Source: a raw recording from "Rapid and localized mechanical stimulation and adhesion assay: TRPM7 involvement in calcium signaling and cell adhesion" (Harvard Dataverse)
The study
The authors vibrate a soft gel beside human umbilical vein endothelial cells (HUVECs) with a glass probe and image calcium. One series varies the gel coating; the other compares siRNA against the ion channel TRPM7 with non-targeting siRNA.

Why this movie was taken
It is one of many recordings in the siRNA series, collected to compare conditions, and was not selected for what it shows. Cells received TRPM7 siRNA 2 days earlier (from the file name) and sit on fibronectin-coated 20 kPa polyacrylamide at 37 C. Left: DIC. Right: same field, YPet/ECFP ratio of the Cameleon calcium sensor (higher = more calcium), log colour scale from blue (<=1.5) through cyan (2.0), green (2.7) and yellow (3.7) to red (>=5). Brightness follows sensor fluorescence; colour in dim areas is unreliable. Widefield, 40x; pixel size about 0.4 µm (inferred). 34 unevenly spaced frames over 721 s: frames 1-5 every 30 s (0-120 s), one stimulus in the gap before frame 6 (193 s), then about 6-7 s apart, slowing to 30 s from frame 19. The vibration (about 207 Hz, probe about 6 µm from the cell edge per the paper) is not filmed, and the probe position is not logged. Fluorescence was smoothed and background-subtracted; no bleach or drift correction.

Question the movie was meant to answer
Does the calcium ratio differ before and after the stimulus in a TRPM7-siRNA cell, and if so where and for how long?

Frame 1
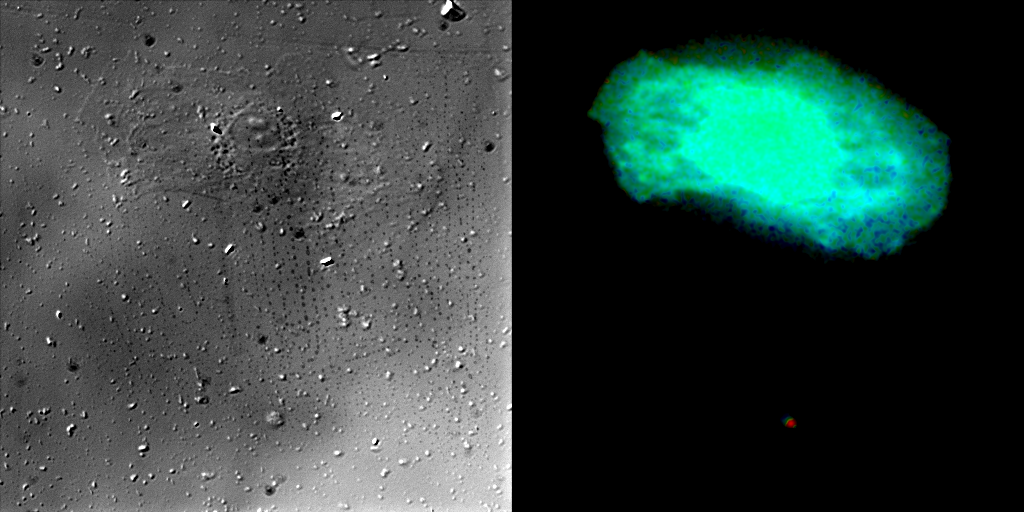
A single human endothelial cell lies spread on a soft, fibronectin-coated gel, to which it probably anchors through integrins and pulls with its actin cytoskeleton. A resting cell like this normally keeps cytosolic calcium near 100 nM by pumping it out across the plasma membrane and into the endoplasmic reticulum. Force can break that balance by opening channels in the membrane or releasing the stores. TRPM7, a calcium- and magnesium-permeable channel fused to a kinase, is one candidate for the force-sensitive entry route. The siRNA should have lowered it, though nothing in this frame shows by how much. The coming vibration asks whether the cell can still raise calcium when the gel beside it shakes.

For now the cell looks healthy and at rest. It is flat and roughly 140 µm long, with intact edges, a smooth oval nucleus holding clear nucleoli, and a collar of granules and vesicles around it. Cameleon, which brings ECFP and YPet together when calcium binds, reads a low, fairly even ratio of about 2 to 2.5, with no hot spot or wave. The stronger signal around the nucleus probably reflects thicker cytoplasm holding more sensor, and the slightly lower, speckled ratio at one thin end is too dim to count as a real calcium gradient. One frame cannot show whether this baseline is steady.

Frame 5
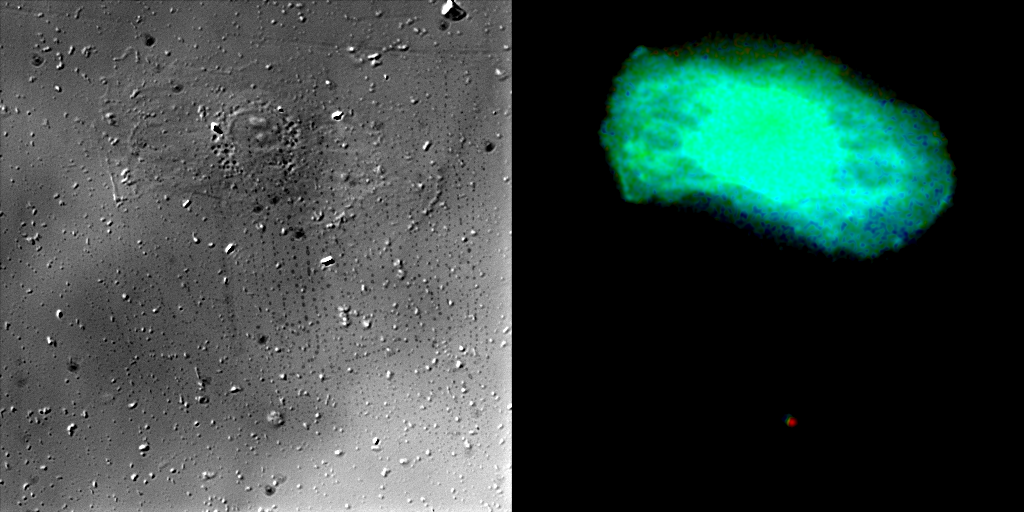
The cell holds its resting calcium while its margins stay active, so it enters the stimulus with a steady baseline. Over five unstimulated frames, about 120 s on the acquisition schedule rather than the labelled 87 s, the Cameleon ratio stays near 2.2 around the nucleus, with no wave or sustained hot spot. The rounded end reads steadily a little lower, near 2.1, which sets its own resting level. Influx and leak are therefore roughly balanced by pumping. The slightly higher patches at the angular end are no larger than the flicker in this thin, dim cytoplasm, and 30 s sampling could miss brief local flickers.

The angular end remodels. Its pointed tip retracts by about 4 to 5 µm, mostly before the second frame, while a neighbouring corner moves outward by a similar amount and a ridge sharpens there in DIC. The rounded end shifts only by a micrometre or two. Probably adhesions release at the tip as Rac-driven actin polymerisation pushes the corner and lifts ruffles. None of this needs a cell-wide calcium rise, so later edge movement alone cannot be credited to the vibration.

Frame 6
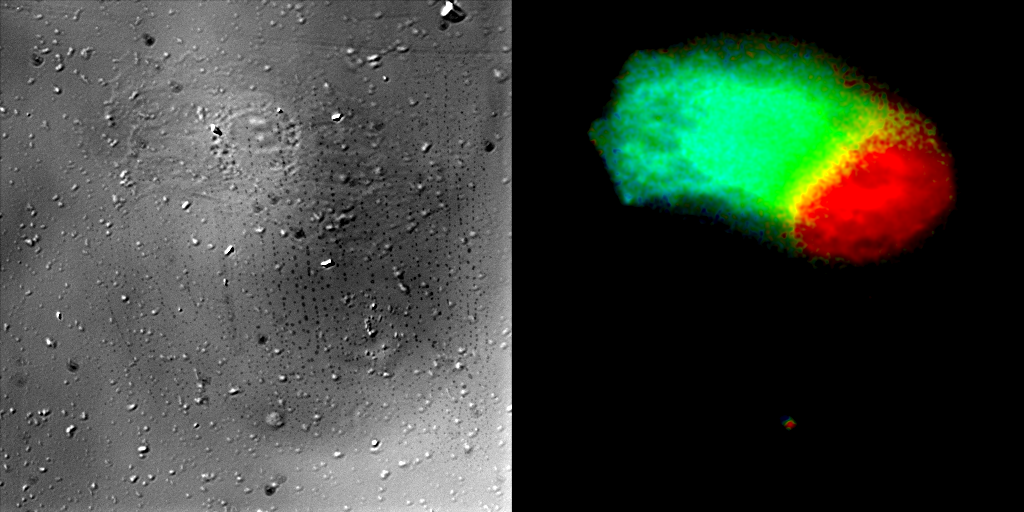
Calcium has risen steeply in one end of the cell, so a cell treated with TRPM7 siRNA can still mount a large response. In this first frame after the stimulus, about 193 s on the acquisition schedule, Cameleon is at or above the scale's ceiling of 5 across the rounded end. It falls over roughly 20 µm to about 3 and reaches about 2.5 beside the nucleus, while the angular end, at about 2.3, is barely above its resting 2.2.

The rise probably began with influx near the probe; shifted debris on the gel off the rounded end hints that the probe worked there. In earlier work with a similar device, removing extracellular calcium abolished most HUVEC responses, whereas emptying the stores or blocking phospholipase C mostly left local ones [PMC3203865]. A slope of this length could form where entering calcium is buffered and pumped as it diffuses inward; the clipped scale makes its edge look sharper than it is. A wave caught mid-travel, with calcium recruiting IP3 receptors ahead of it, is also possible, as is a small membrane tear, although the edge looks intact. The angular end's tip has advanced by 3 to 4 µm, which resembles its earlier remodelling and occurs where calcium is still low.

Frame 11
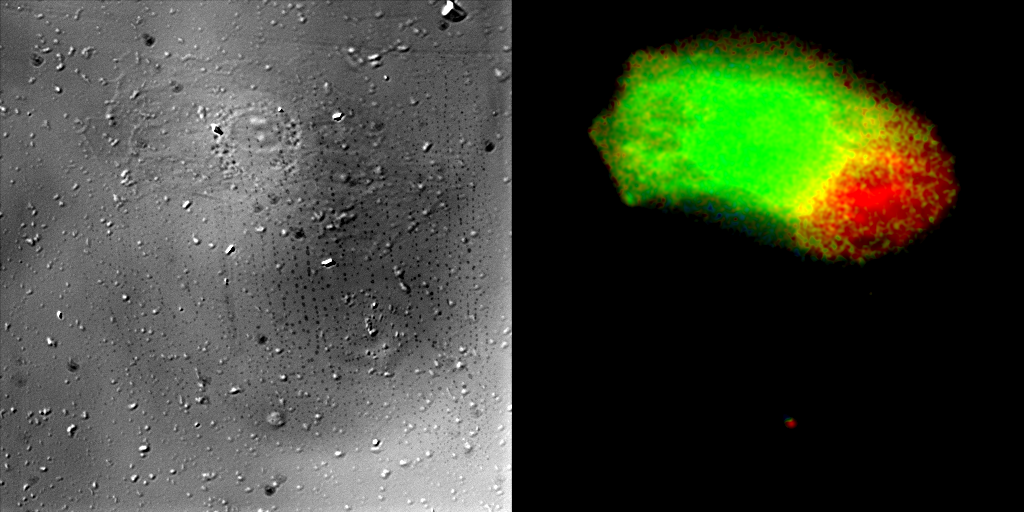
The cell now fires a second, separate calcium release at its far, angular end, while the first rise stays put. The rounded end is fullest in the second post-stimulus frame and then slowly shrinks; its border advances only a few micrometres, which favours a confined rise over a wave caught mid-travel. Meanwhile the rest of the cell creeps up, to about 2.4 in the angular end. About 12 s after the first post-stimulus frame on the acquisition schedule, a focus lights up in the angular end, with lower calcium still between the two. One frame later most of that end is at the ceiling. The front has moved roughly 2 µm/s toward the nucleus and about 5 µm/s toward the far corner, consistent with regenerative release from the ER. Within about 13 s more it falls to around 3, so clearance works well there.

IP3 or the small calcium rise probably crossed the cell and tipped sensitive stores. A spontaneous event is possible, since other HUVECs in this dataset show calcium rises in their pre-stimulus frames; the delay makes direct mechanical triggering less likely. The perinuclear region climbs only from about 2.4 to 2.9, perhaps by diffusion into a thick, buffered volume. The rounded end keeps a core near 5, suggesting continuing influx, a slow-sealing leak or slower clearance.

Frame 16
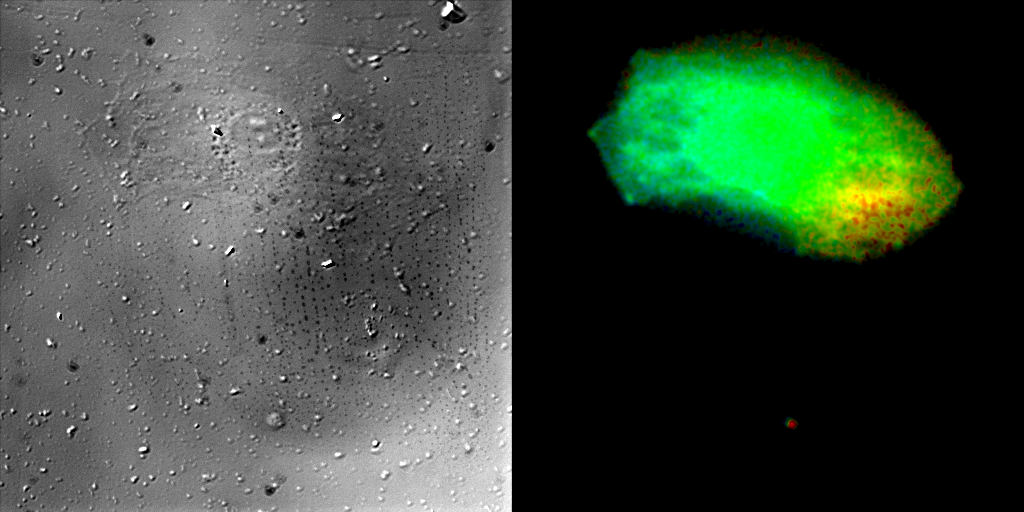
The cell is clearing calcium everywhere, but the rounded end recovers last. Over about 33 s on the acquisition schedule, Cameleon falls in the angular end from about 3 to 2.4, not far above its resting 2.2, so that release was a single brief pulse with no second firing. The perinuclear region eases from about 2.9 to 2.6. A patch over the nucleus stays slightly higher than the cytoplasm on its angular side, perhaps because nuclear calcium must leave through pores before pumps reach it, or because calcium still drains in from the rounded end.

In the rounded end, the core drops from the ceiling to about 4 within the first 20 s, then slows, ending just below 4. It shrinks in place, without moving toward the nucleus. Pumps and exchangers probably remove most of the load while a smaller entry persists, through channels, store-operated influx or a resealing leak. This recovery weakens the case for a large open tear. Locally slow clearance could look the same.

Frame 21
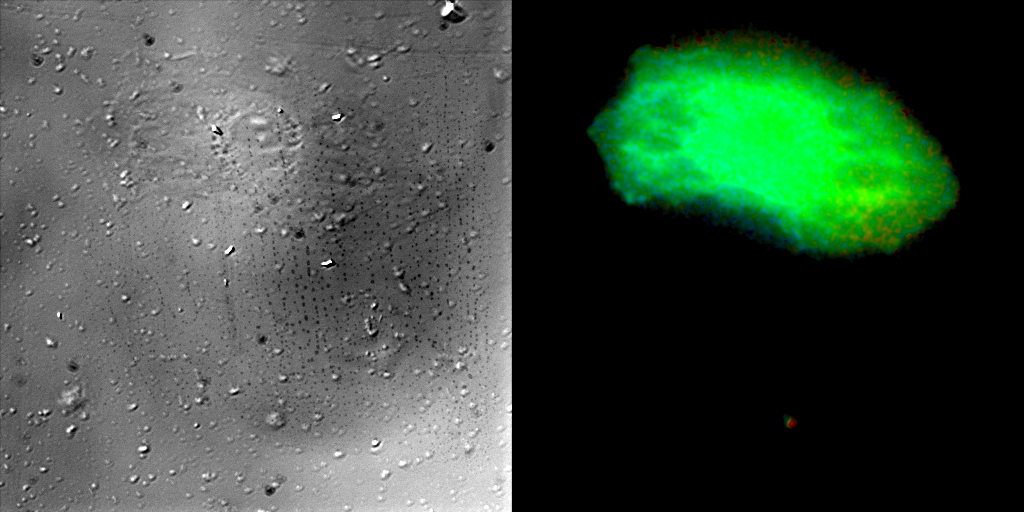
The rounded end nears the end of its recovery, about 160 s after the first post-stimulus frame. Over roughly 95 s on the acquisition schedule, its core falls from just below 4 to about 3, leaving a faint patch above the angular end's 2.4 to 2.5. It thins in place and sends no wave toward the nucleus, where the ratio stays near 2.5 to 2.6. The extra calcium entry is probably closing, whether by channel inactivation or membrane resealing, while pumps clear the remainder. A large persistent tear is now unlikely.

In one frame, about 30 s before this one, Cameleon rises to roughly 2.6 across the angular end, then falls back. This may be a weak second store release, poorly sampled, perhaps from partly refilled ER. However, the rounded end dips in that same frame, to about 2.7, and then edges up again while the nuclear region stays unchanged. Opposite shifts at the two ends could equally be a tilt in the ratio image, so neither a second release nor an abrupt drop in the rounded end is established.

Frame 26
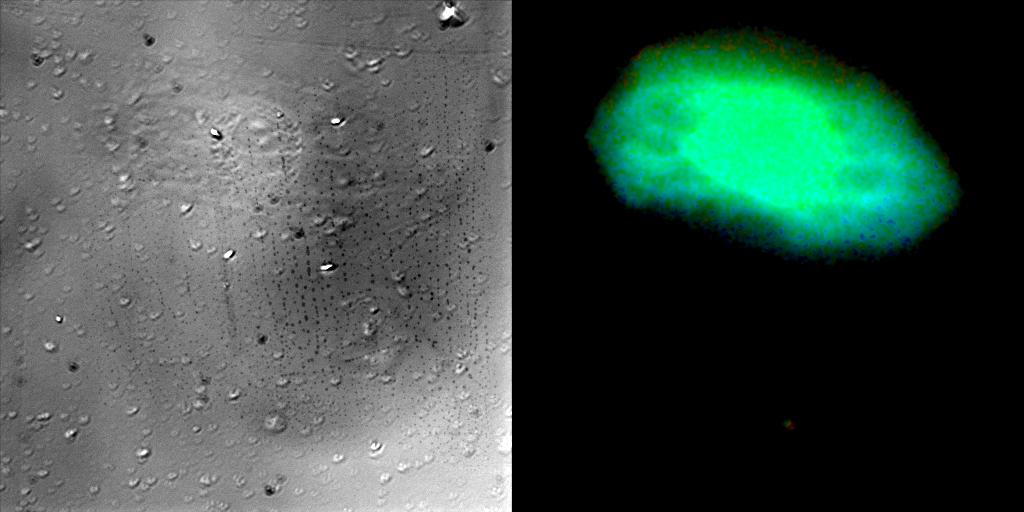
The cell finishes clearing its calcium load, and the rounded end settles back as its lowest-reading part, as it was before the stimulus. Over about 150 s on the acquisition schedule, its patch falls from just under 3 to about 2.6 within the first 30 s and blends with the angular end by 60 s, roughly 220 s after the first post-stimulus frame. It then eases to about 2.2. The extra entry has evidently shut down, so any membrane damage there has probably resealed.

The difference from the nuclear region is not an undershoot. The rounded end rested near 2.1 against 2.2 at the nucleus, and both now sit about 0.1 above those values. Calmodulin-activated plasma-membrane pumps and SERCA have therefore brought calcium almost back to its set point without visibly overshooting it. The small remaining excess may be residual calcium or an uncorrected shift in the sensor ratio; YPet bleaching would lower the ratio, so it cannot explain an excess.

The angular end shows no further release at 30 s sampling, so the possible second release noted earlier did not begin an oscillation. The cell stays spread; its softer edges reflect focus loss, which hides small edge movements.

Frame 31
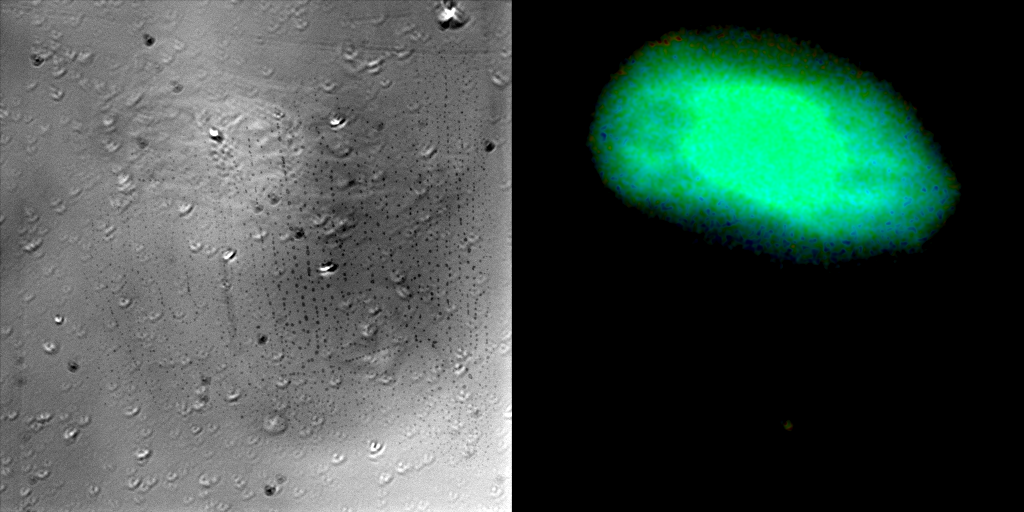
The cell has returned to rest and stays there: over about 150 s on the acquisition schedule, to roughly 460 s after the first post-stimulus frame, no new wave or hot spot appears. Cameleon holds near 2.3 around the nucleus, so leak and pumping are balanced again. Slow oscillations are unlikely, although 30 s sampling could miss a brief release.

The two ends are just as steady, near 2.3 in the angular end and 2.2 in the rounded end. The whole cell drifts down by only about 0.02. The smallest residual calcium load clearing, or slow YPet bleaching, could each do this; a baseline that sags slowly between stimuli is also seen in another TRPM7-siRNA cell of this dataset, so it need not mean a calcium change.

The cell remains spread without blebbing, so the large calcium load has probably caused no lasting injury. Continuing focus loss smooths the outline, so modest retraction at the margins cannot be judged here. How much TRPM7 remains is still unknown.

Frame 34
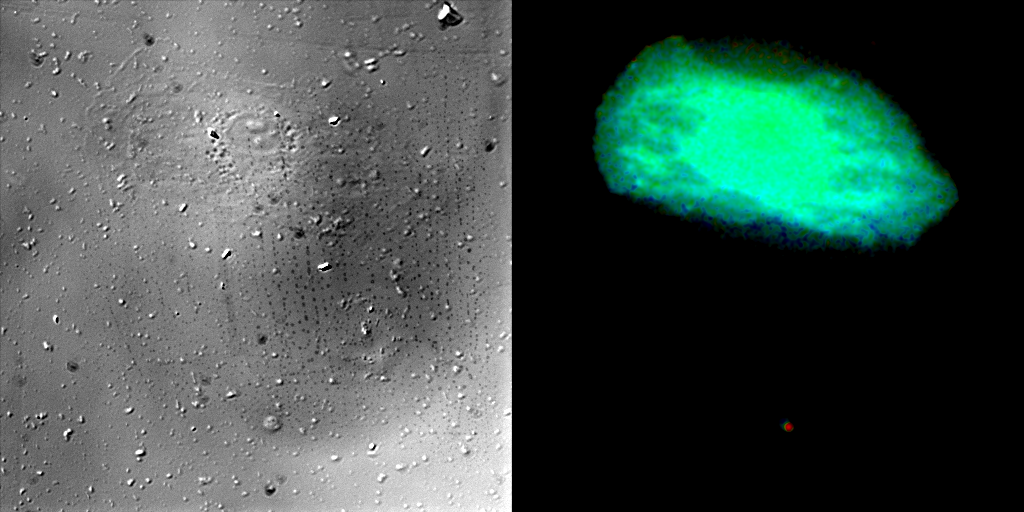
The cell ends the recording at rest, but with a changed outline, about 530 s after the first post-stimulus frame. Cameleon holds near 2.3 around the nucleus and 2.2 to 2.3 in the thin ends over the last 70 s or so on the acquisition schedule, with no new wave or hot spot. Sharp focus returns at about 710 s without moving these values much, so they are not a product of blur.

Refocusing shows an oval nucleus with clear nucleoli, its collar of vesicles and margins without blebs. It also shows that the rounded end has narrowed: compared with the sharp frames before the stimulus, both its flanks lie about 5 to 7 µm inward while its tip is some 3 µm farther out. One shoulder of the angular end has spread outward by a similar distance. The cell has thus withdrawn where calcium was highest and extended at the other end, perhaps by local myosin contraction or adhesion release, although its margins were already moving before stimulation.

Overall, the stimulus was followed by a confined rise in the rounded end lasting about 200 to 220 s and a brief, delayed release in the angular end. This cell can thus respond after TRPM7 siRNA, but without measured knockdown, residual TRPM7, other channels and transient membrane damage all remain possible sources.

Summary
A resting endothelial cell keeps cytosolic calcium low by balancing leak against pumping, and force can upset this through channels, store release or membrane damage. Times follow the acquisition schedule. From 0 to 120 s Cameleon stayed near 2.1 to 2.2. At 193 s, the first frame after the stimulus, the rounded end read 5 or more, falling to 3 over about 20 µm, while the angular end was near rest. About 12 s later a separate focus lit in the angular end, filled most of it within one frame, and fell to about 3 by 225 s, probably a regenerative ER release. The perinuclear region rose only to about 2.9. The core of the rounded end shrank in place, to just below 4 by 258 s and about 3 by 353 s, and matched the angular end by about 413 s. It then settled near 2.2, slightly above its resting 2.1, with no undershoot. The cell stayed at rest, attached and unblebbed to 721 s, though its rounded end had narrowed.

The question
Partly. In this cell the ratio clearly differs before and after the stimulus: frames 1-5 are steady, and frame 6 (label 109 s) shows the rounded end at or above 5. That rise lasted about 200 to 220 s, still visible at label 437 s and gone by label 481 s. The angular end rose later, in frames 8-9 (labels 153-175 s), and was down to about 2.4 by 258 s. The perinuclear rise was small. Onset is unknown because of the 73 s gap, the peak is clipped, and the probe was not logged. Other cells of the dataset vary widely: a non-targeting cell gave a small local rise gone within about 25 s, and a TRPM7-siRNA cell ignored one stimulus but answered the next strongly. One cell without measured knockdown therefore cannot show what TRPM7 contributes, or exclude membrane damage.

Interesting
1. The far end fired while lower calcium still separated it from the hot end, after a slight rise had crossed the cell. A messenger such as IP3 may have tipped sensitive stores; in earlier work, thapsigargin or a phospholipase C blocker left mostly local responses near the probe [PMC3203865]. The delay is clear, the cause a guess, and some cells in this dataset show rises before any logged stimulus. Repeating those blockers here should abolish it; calcium-free medium would test dependence on entry.

2. The hot end stayed confined behind a border about 20 µm wide. Sustained local entry balanced by pumps or mitochondria could hold it there; confinement is well supported, mechanism is not, and clipping sharpens the edge. Calcium-free medium, mitochondrial uncoupling and a membrane-impermeant dye present during vibration would separate entry, uptake and tearing.

3. The hot end changed from rounded to pointed: by 258 s its tip had formed, and by 710 s both flanks lay about 5 to 7 µm inward, while a shoulder of the angular end had spread outward. Most of the narrowing came after 353 s, when calcium was nearly normal, but focus loss hides its exact timing. Calcium-driven myosin contraction or adhesion release is possible, but edges are dim and margins moved before stimulation. Lifeact and paxillin imaging with blebbistatin, BAPTA and unstimulated cells would test it.

